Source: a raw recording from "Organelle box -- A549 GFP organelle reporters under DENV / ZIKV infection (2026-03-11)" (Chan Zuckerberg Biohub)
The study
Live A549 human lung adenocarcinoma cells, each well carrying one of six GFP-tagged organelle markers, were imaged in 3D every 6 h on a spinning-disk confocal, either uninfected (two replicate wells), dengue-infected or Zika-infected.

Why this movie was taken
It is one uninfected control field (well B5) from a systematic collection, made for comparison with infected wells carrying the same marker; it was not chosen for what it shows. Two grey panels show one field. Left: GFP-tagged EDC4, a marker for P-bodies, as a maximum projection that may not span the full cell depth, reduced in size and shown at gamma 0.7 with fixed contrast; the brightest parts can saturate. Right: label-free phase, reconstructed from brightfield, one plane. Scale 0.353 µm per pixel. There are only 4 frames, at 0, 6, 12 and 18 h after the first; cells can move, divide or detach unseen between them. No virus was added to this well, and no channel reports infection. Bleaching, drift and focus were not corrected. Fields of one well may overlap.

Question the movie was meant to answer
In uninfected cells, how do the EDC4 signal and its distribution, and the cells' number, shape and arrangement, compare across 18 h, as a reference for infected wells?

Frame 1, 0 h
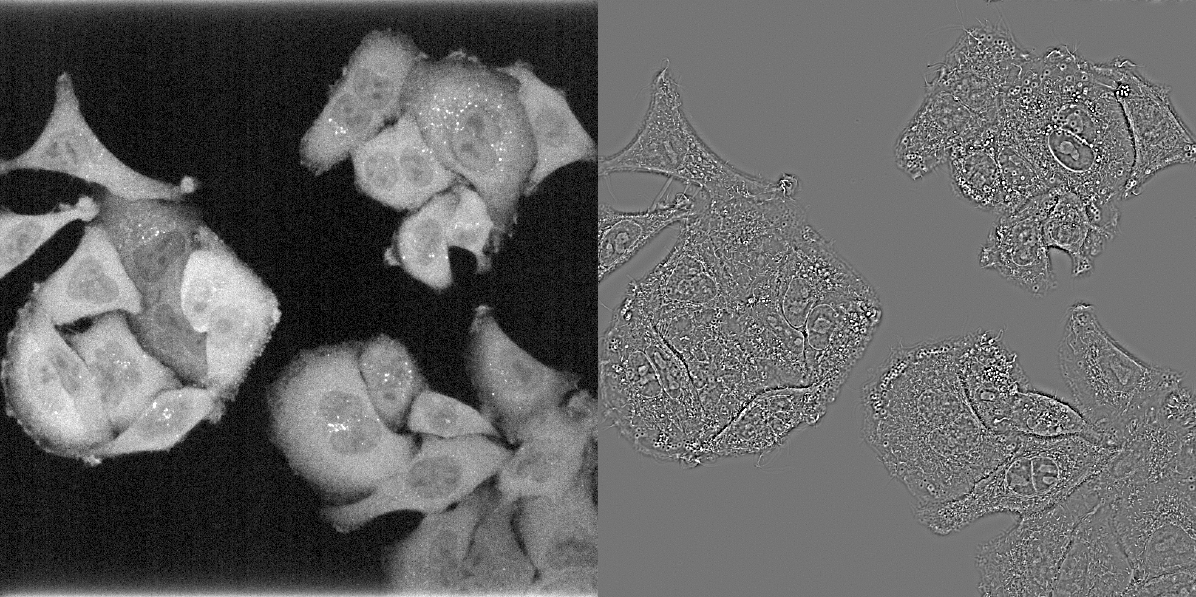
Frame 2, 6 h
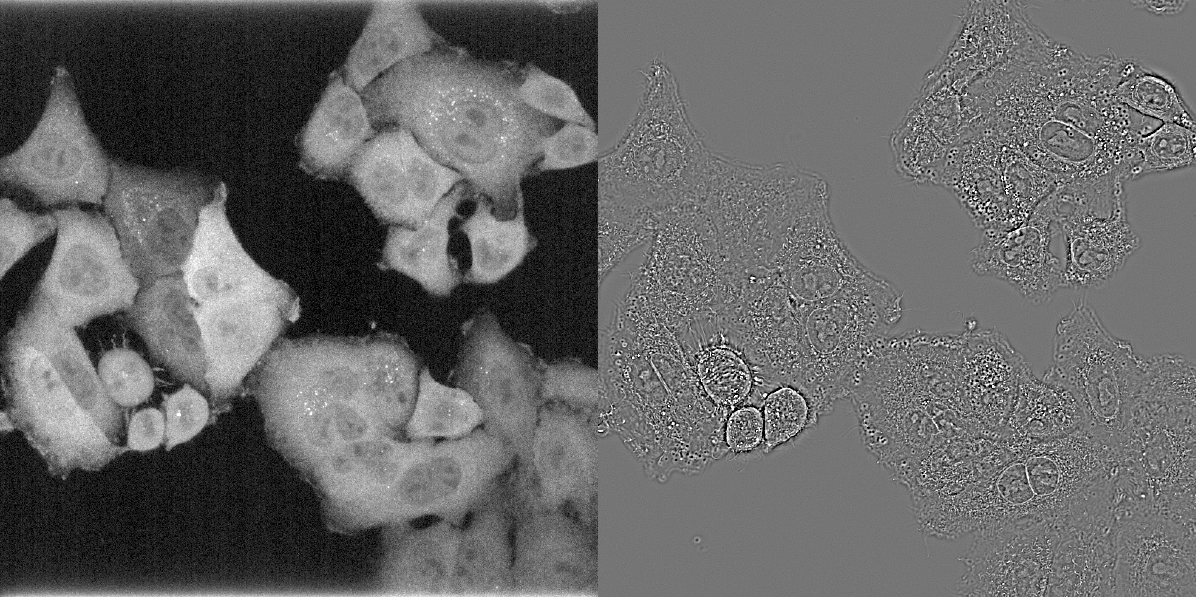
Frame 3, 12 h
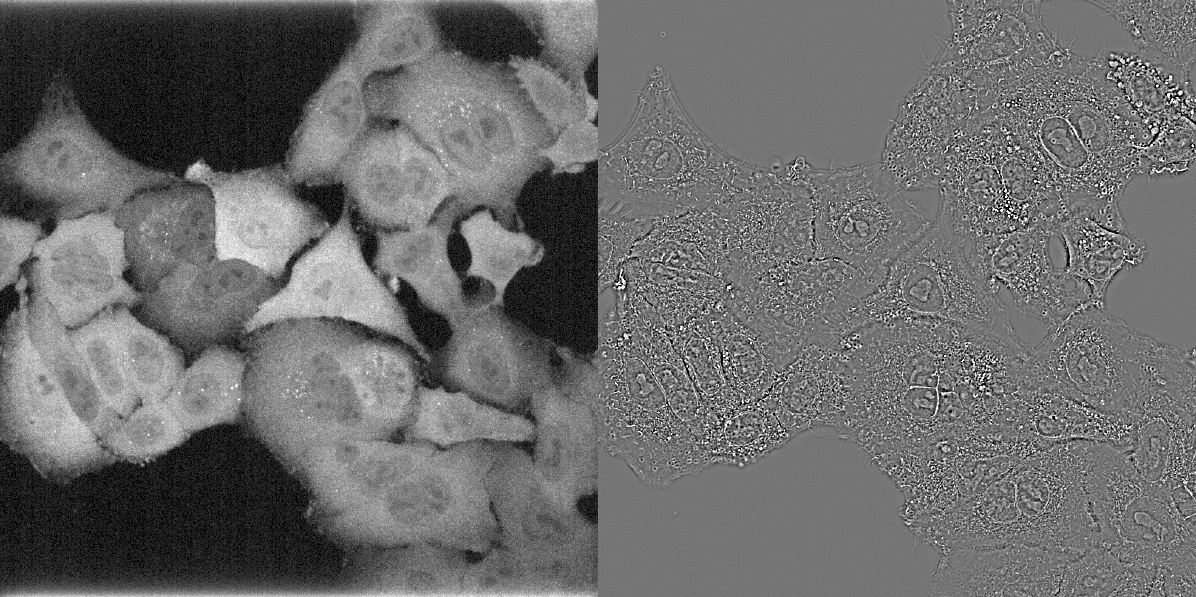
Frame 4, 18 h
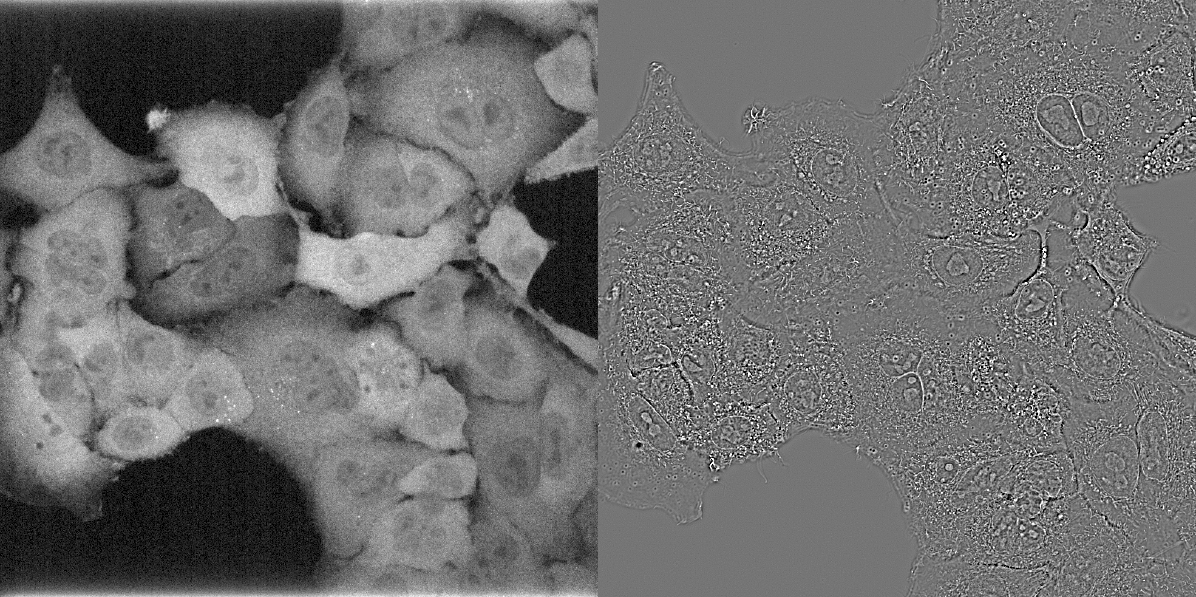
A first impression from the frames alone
A bordered neighbour becomes a round body inside the outline of the large lower cell: cell-in-cell, overlap or fusion. Frames: at 0 h a dark border separates this cell from the large one. At 6 h the border is gone and its puncta lie within a common outline. At 12 and 18 h it is a rounder, brighter territory with several small dark spots and puncta, apparently without a sharp dark gap on the side facing the large cell's nuclei. Known: entosis in epithelial cancer cells gives a rounded live inner cell, often beside a deformed or multinucleate host. Inference: rounding and brightening fit an internalised or overlying thicker cell. Complete fusion fits less well because the EDC4 levels become more different, not equal. The dark spots could be nucleoli or vacuoles. Seen in an uninfected well, this would be a baseline for structures that might be called syncytia in infected wells.

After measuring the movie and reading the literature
Touching cells whose border fades, probably not cell-in-cell
In one pair of uninfected lung cancer cells the dark gap between them almost closes, so one can look as if it sits inside the other, but it lies at the pair's outer edge and most likely stays a separate cell; a side view, which could prove this, is not available.

The tests that would settle this, z-slices, a membrane marker and photobleaching, cannot be run on these movies. What follows concerns one cell pair.

At 0 h a puncta-bearing A549 cell lies beside a large cell with two nuclei, with a dark GFP gap and a strong phase line between them. By 6 h the GFP dip has fallen from 0.26-0.37 to 0.04-0.08, and it stays at or below 0.11. A faint dip above the within-cell null remains in 8 of 9 later lines, so the border fades rather than vanishes. The phase line is also nearly lost, while a line between nuclei stays measurable. The neighbour ends brighter than the large cell (ratio about 0.78 to 1.19). The reader's description is essentially right, except that dark spots are present from 0 h and remain unidentified.

Cell-in-cell is not the best reading. Just outside the body, 12 of 24 sectors at 12 h are dark and only 7 of 24 meet a shelf near the large cell's level, all on or near its side. At 18 h the body also closes its gap to an outside third cell. No vacuole ring or crescent nucleus was noticed, though entosis in adherent cells shows both (PMC5624876). Against my reading: at 18 h 12 of 24 sectors are shelf-like, four of them facing the third cell; a dim sheet of unknown owner lies outside some edges; the putative host is multinucleate. A tight early enclosure is not excluded (about 10%).

Complete fusion is unlikely, since the levels diverge across a step. Mixing of puncta was not measured.

Fading of a gap is weak evidence for either event. In another uninfected well one pair, picked by eye, fades similarly (dip 0.31 to 0.00) and stays distinct. A maximum projection can hide a gap under an overlapping sheet, and may well contribute here.

By eye, the large cell's two nuclei at 0 h become about five in its former territory at 6 h and four plus two by 12 h. I infer an unseen abnormal division of one binucleate cell (about 70%); no mitosis was seen, and its link to the fading border is untested. Such divisions are well documented elsewhere (PMC6721694; PMC2669054).

No paper accompanies the record. The modest lesson is that in these two uninfected examples a missing dark border did not by itself show a syncytium. Nothing general is new.

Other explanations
1. Cell-in-cell / entosis, about 10%. For: rounder, brighter body; multinucleate putative host, as entotic hosts often are (PMC5505699); a dim sheet outside the body in some sectors could be a thin host wrap. Against: dark beyond the edge in 12 of 24 sectors at 12 h; no vacuole ring or crescent nucleus noticed by eye; no clear shrinkage by eye from 6 to 18 h (size was not measured), whereas the published course is about 1, 7, 3, 3 and >24 h with shrinkage in the second stage (PMC5624876). A tight early enclosure would escape these checks.

2. Complete fusion, about 3%. For: levels nearly equal at 6 h (ratio 0.90) and phase line lost. Against: later divergence across a step, residual dip. Puncta mixing was not measured.

3. Narrow cytoplasmic bridge, about 2%; untestable here.

4. Projection or focus effect, about 4% as the whole story. A maximum projection hides a gap under any overlapping sheet, and one phase plane can miss a sloping border; nuclear lines stay sharp at 12 h in the same cell. As a contributor to the fading it is likely, and is part of the overlap reading.

5. The later body is a daughter or another cell, not the 0 h neighbour, about 3%. Position, puncta and granules suggest persistence by eye; 6 h gaps prevent proof.

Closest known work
Nearest: PMC5624876 (passages opened), entosis in adherent A431 and MCF7. Same: adherent epithelial cancer cells, a rounded body beside a host, basal rate 1.5-2%; it also notes cell-over-cell spreading (after brefeldin A). Differs: vacuole and crescent host nucleus, not noticed here; not A549. What is left as new here: nothing general, only one A549 example of a look-alike at 6 h spacing.

PMC5505699 (passages opened): mitosis-driven entosis in adherent cells, hosts often multinucleate. Differs: there the dividing cell is internalised; here the putative host seems to have divided.

PMC6721694 (passages opened): polyploid cells, unheated controls included, divide in two or more directions; cites 97% of binuclear HeLa cells forming three or four daughters. Same kind as the inferred division; other cell lines.

PMC2669054 (passages opened): multinucleation mostly by failed cytokinesis, one apparent fusion. Same question; different tumour.

PMC2289843 (passages opened): multipolar mitoses with three or four daughter nuclei. Not A549.

PMC6199859 (passages opened): polynucleate giant A549 cells after staurosporine; these cells are untreated.

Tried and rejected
Withdrawn on re-checking: "both gone" for the border (a faint dip stays above the within-cell null), "no shelf" as an absolute (shelf-like in 7 and 12 of 24 sectors) and "puncta do not mix" (not measured). Automatic nuclear segmentation fragmented or merged nuclei and was not used. Dark-spot matching (first attempt failed) was inconclusive. Phase registration gave implausible shifts and the zero GFP shift may reflect fixed camera pattern, so drift is judged only by eye. Two control lines in the main movie (elongated/large cell at 0 h; lower cell at 6 h) and the left-hand pair in uninfected1_8 crossed nuclei or slopes and are not relied on. A border survey in uninfected1_3 and 2_1 was viewed but not measured. Searches for A549 cell-in-cell and for overlap mistaken for syncytia found no direct match, which does not show absence from print.

